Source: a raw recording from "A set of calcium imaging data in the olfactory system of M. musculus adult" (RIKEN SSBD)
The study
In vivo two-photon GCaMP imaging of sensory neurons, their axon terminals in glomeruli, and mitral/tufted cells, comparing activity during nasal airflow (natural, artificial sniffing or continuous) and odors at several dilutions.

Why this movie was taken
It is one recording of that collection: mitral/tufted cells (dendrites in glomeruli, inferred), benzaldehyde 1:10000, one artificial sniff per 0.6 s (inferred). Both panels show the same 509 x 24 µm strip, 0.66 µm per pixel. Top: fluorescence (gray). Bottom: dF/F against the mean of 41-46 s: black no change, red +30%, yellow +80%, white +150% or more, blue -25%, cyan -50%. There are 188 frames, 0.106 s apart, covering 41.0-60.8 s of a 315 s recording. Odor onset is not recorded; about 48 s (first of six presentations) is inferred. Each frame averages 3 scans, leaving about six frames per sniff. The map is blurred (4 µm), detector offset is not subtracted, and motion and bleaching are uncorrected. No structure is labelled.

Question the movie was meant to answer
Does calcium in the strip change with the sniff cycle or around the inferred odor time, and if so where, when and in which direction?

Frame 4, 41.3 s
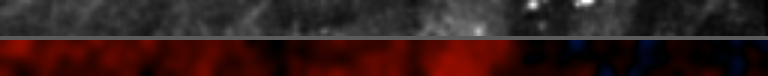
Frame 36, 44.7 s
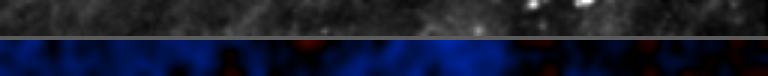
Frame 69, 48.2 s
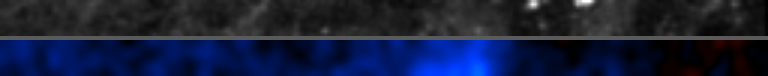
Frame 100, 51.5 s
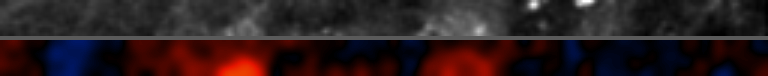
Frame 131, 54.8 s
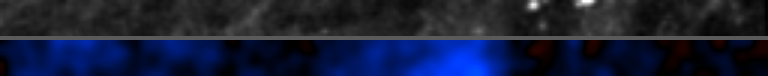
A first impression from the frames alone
The core of the airflow domain largely misses the second odor pulse that the other patches express. Seen: in the kymograph line through the domain, the first odor pulse is large at all depths. In the second (about 49.5-49.7 s) only the upper part rises, to roughly its ordinary sniff level, while the lower part stays near mean. At 49.5 s the tissue next to the domain is about 40% up and the far patch about 80% or more, but the core is near mean. At 50.0 s the core is back at an ordinary deep trough while the far patch is still about 35% up. Inference: a first-sniff-only response suggests rapid feedback or lateral inhibition, receptor adaptation, or depression at the sensory synapse specific to this glomerulus. The upper-lower split suggests separate dendritic compartments, or a second glomerulus overlapping the domain.

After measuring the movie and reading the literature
Airflow-driven bulb patch adds little on second sniff
In one recording of a strip of mouse olfactory bulb, the core of a patch that responds to every puff of air brightened strongly at the first odor sniff but at the second reached only about its usual air-puff level; the cause is not established, because another patch with little air response also weakened.

What could not be tested comes first: the finding rests on one odor presentation in one movie, later presentations are absent, and no measurement identifies a mechanism.

Each artificial sniff (0.60 s) makes one domain brighten and dim. The question was whether its core ignores the second of two odor pulses. After removing the ordinary sniff rhythm, the odor-added second cycle is 0.88 of the first in the far patch, 0.78-0.96 beside the domain, 0.44 in its upper core, 0.09 in its lower core and about zero in the small spot. This survives a one-frame phase error. But the pulse is not absent: the lower core reaches +19.6%, like an ordinary sniff peak (20.5±3.2%, n=28). The odor adds little; the response remains. Landmarks stay in place and in focus and the core is not clipped. Three-scan averaging could distort a single peak but not the cycle mean.

The continuous-airflow movie shows the same field. There the core does respond to the second pulse (lower core +53.5%, ratio 0.61), though relatively less than most neighbours. In raw fluorescence its second peak is about equal in the two conditions, within a display-gain uncertainty of roughly 10%, while sniffing nearly doubles the pre-odor level. Adding the continuous-air response to the sniff template predicts 110-129 at the second pulse; 85 is observed. That suggests adaptation plus occlusion between odor and airflow drive.

One measurement goes against it. The right patch hardly responds to airflow, yet its second pulse falls from 0.86 to 0.52 of the first when sniffing replaces continuous air, a loss like the core's. Airflow occlusion cannot account for that; patch-specific adaptation, lateral inhibition, or odor timing in this trial could. I therefore hold the occlusion account at about 0.4, and fast inhibition at about 0.2. An indicator ceiling is excluded because the first pulse was far brighter.

The upper-lower split has a simple account. A mixture of lower-core and adjacent-tissue signals, fitted without the second pulse, predicts the upper core's second pulse within about 4 units in 2 of 2 movies; the lower core alone does not. Overlapping glomeruli or out-of-focus neuropil suffice; dendritic compartments are unsupported.

Sniff-to-sniff adaptation that differs between glomeruli and odors is known (PMC8578712), as is bulb drive by nasal flow (PMC3027679). The source paper could not be read. What remains is one example of a condition-dependent loss of the second odor response, worth checking in the five later presentations.

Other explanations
1. Patch-specific adaptation, receptor or sensory synapse, alone (about 0.25). For: the core's ratio is also low with continuous air, and there it falls with sniff amplitude inside the domain and neighbour (Spearman -0.62, 80 correlated samples). Against: the loss is larger with sniffing in core and right patch.
2. Rapid lateral or feedback inhibition (about 0.2). For: it can hit both core and right patch regardless of their airflow response; peak drive at the second odor cycle is 35 against 46.5±5.2 ordinarily (3.5-frame decay). Against: cycle-mean drive is not clearly below ordinary (-0.2 to -1.5, null sd about 1.25), and post-odor deficits occur in far and right patches and in continuous air. Test (GABA block) cannot be run.
3. Odor delivery or timing relative to the sniff, or trial-to-trial variation (about 0.15). For: two unrelated patches lose their second pulse in a single trial, and odor timing is unrecorded. Against: far, mid and adjacent areas keep 0.78-0.96.
4. Normalisation by sniff-inflated baseline: contributes to how the map looks, but raw odor-added fluorescence also falls (55.5 to 17.7 units).
5. Axial or lateral shift (<0.05): landmarks stable.
6. Separate dendritic compartments (about 0.07 for the split): unnecessary, not excluded.

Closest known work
Nearest opened: PMC8578712. Glutamate signals on mitral/tufted cells across repeated inhalations show adaptation, facilitation and suppression depending on odorant and concentration; multisynaptic block reduces adaptation. Same: sniff-to-sniff waning that differs with glomerulus-odor pair. Left as new at most: the comparison of one domain's second odor pulse under pulsed and continuous air, from one trial each.
PMC3027679 (opened): nasal flow modulates mitral/tufted activity and reshapes odor response in rat. Same: air and odor both drive the bulb. Differs: electrophysiology and flow rate; no second-pulse loss in the passages read.
PMC6397952 (opened): responses depend on the previous sniff's concentration. Same: one-sniff history dependence. Differs: unit spiking.
PMC6597857 (opened): artificial inhalation imaging; 0.25 Hz chosen to minimise adaptation; clean-air responses in 9.5% of superficial tufted cells and no mitral cells.
PMC8369031 (opened): review of adaptation and background effects.
PMC3398873 (opened): sniff frequency and flow effects; not second-sniff specific.
PMC4585128 (abstract only): habituation from reduced peripheral input after 30 s odor.

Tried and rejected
Motion or focus: rejected with landmarks; a first landmark window (x 640-750) lost correlation during odor, probably because it includes the edge of the right patch; x 690-755 did not. Saturation: only the fixed bead near x 584 clips. Grey fluorescence agrees with the colour map. Averaging and excerpting: each frame averages 3 scans, about 5.65 frames per sniff, which blurs and can misphase single-frame peaks (peak ratio 0.09-0.61 under ±1 frame shift) but cannot remove a cycle-mean response. The 4 µm blur can mix neighbouring tissue into the core edge, but grey data at the unblurred display level agree. The 20 s excerpt leaves one presentation, so chance variation between presentations cannot be excluded. Deconvolution with 2.5, 3.5 and 5 frame decay: suppression below ordinary sniffing not established.

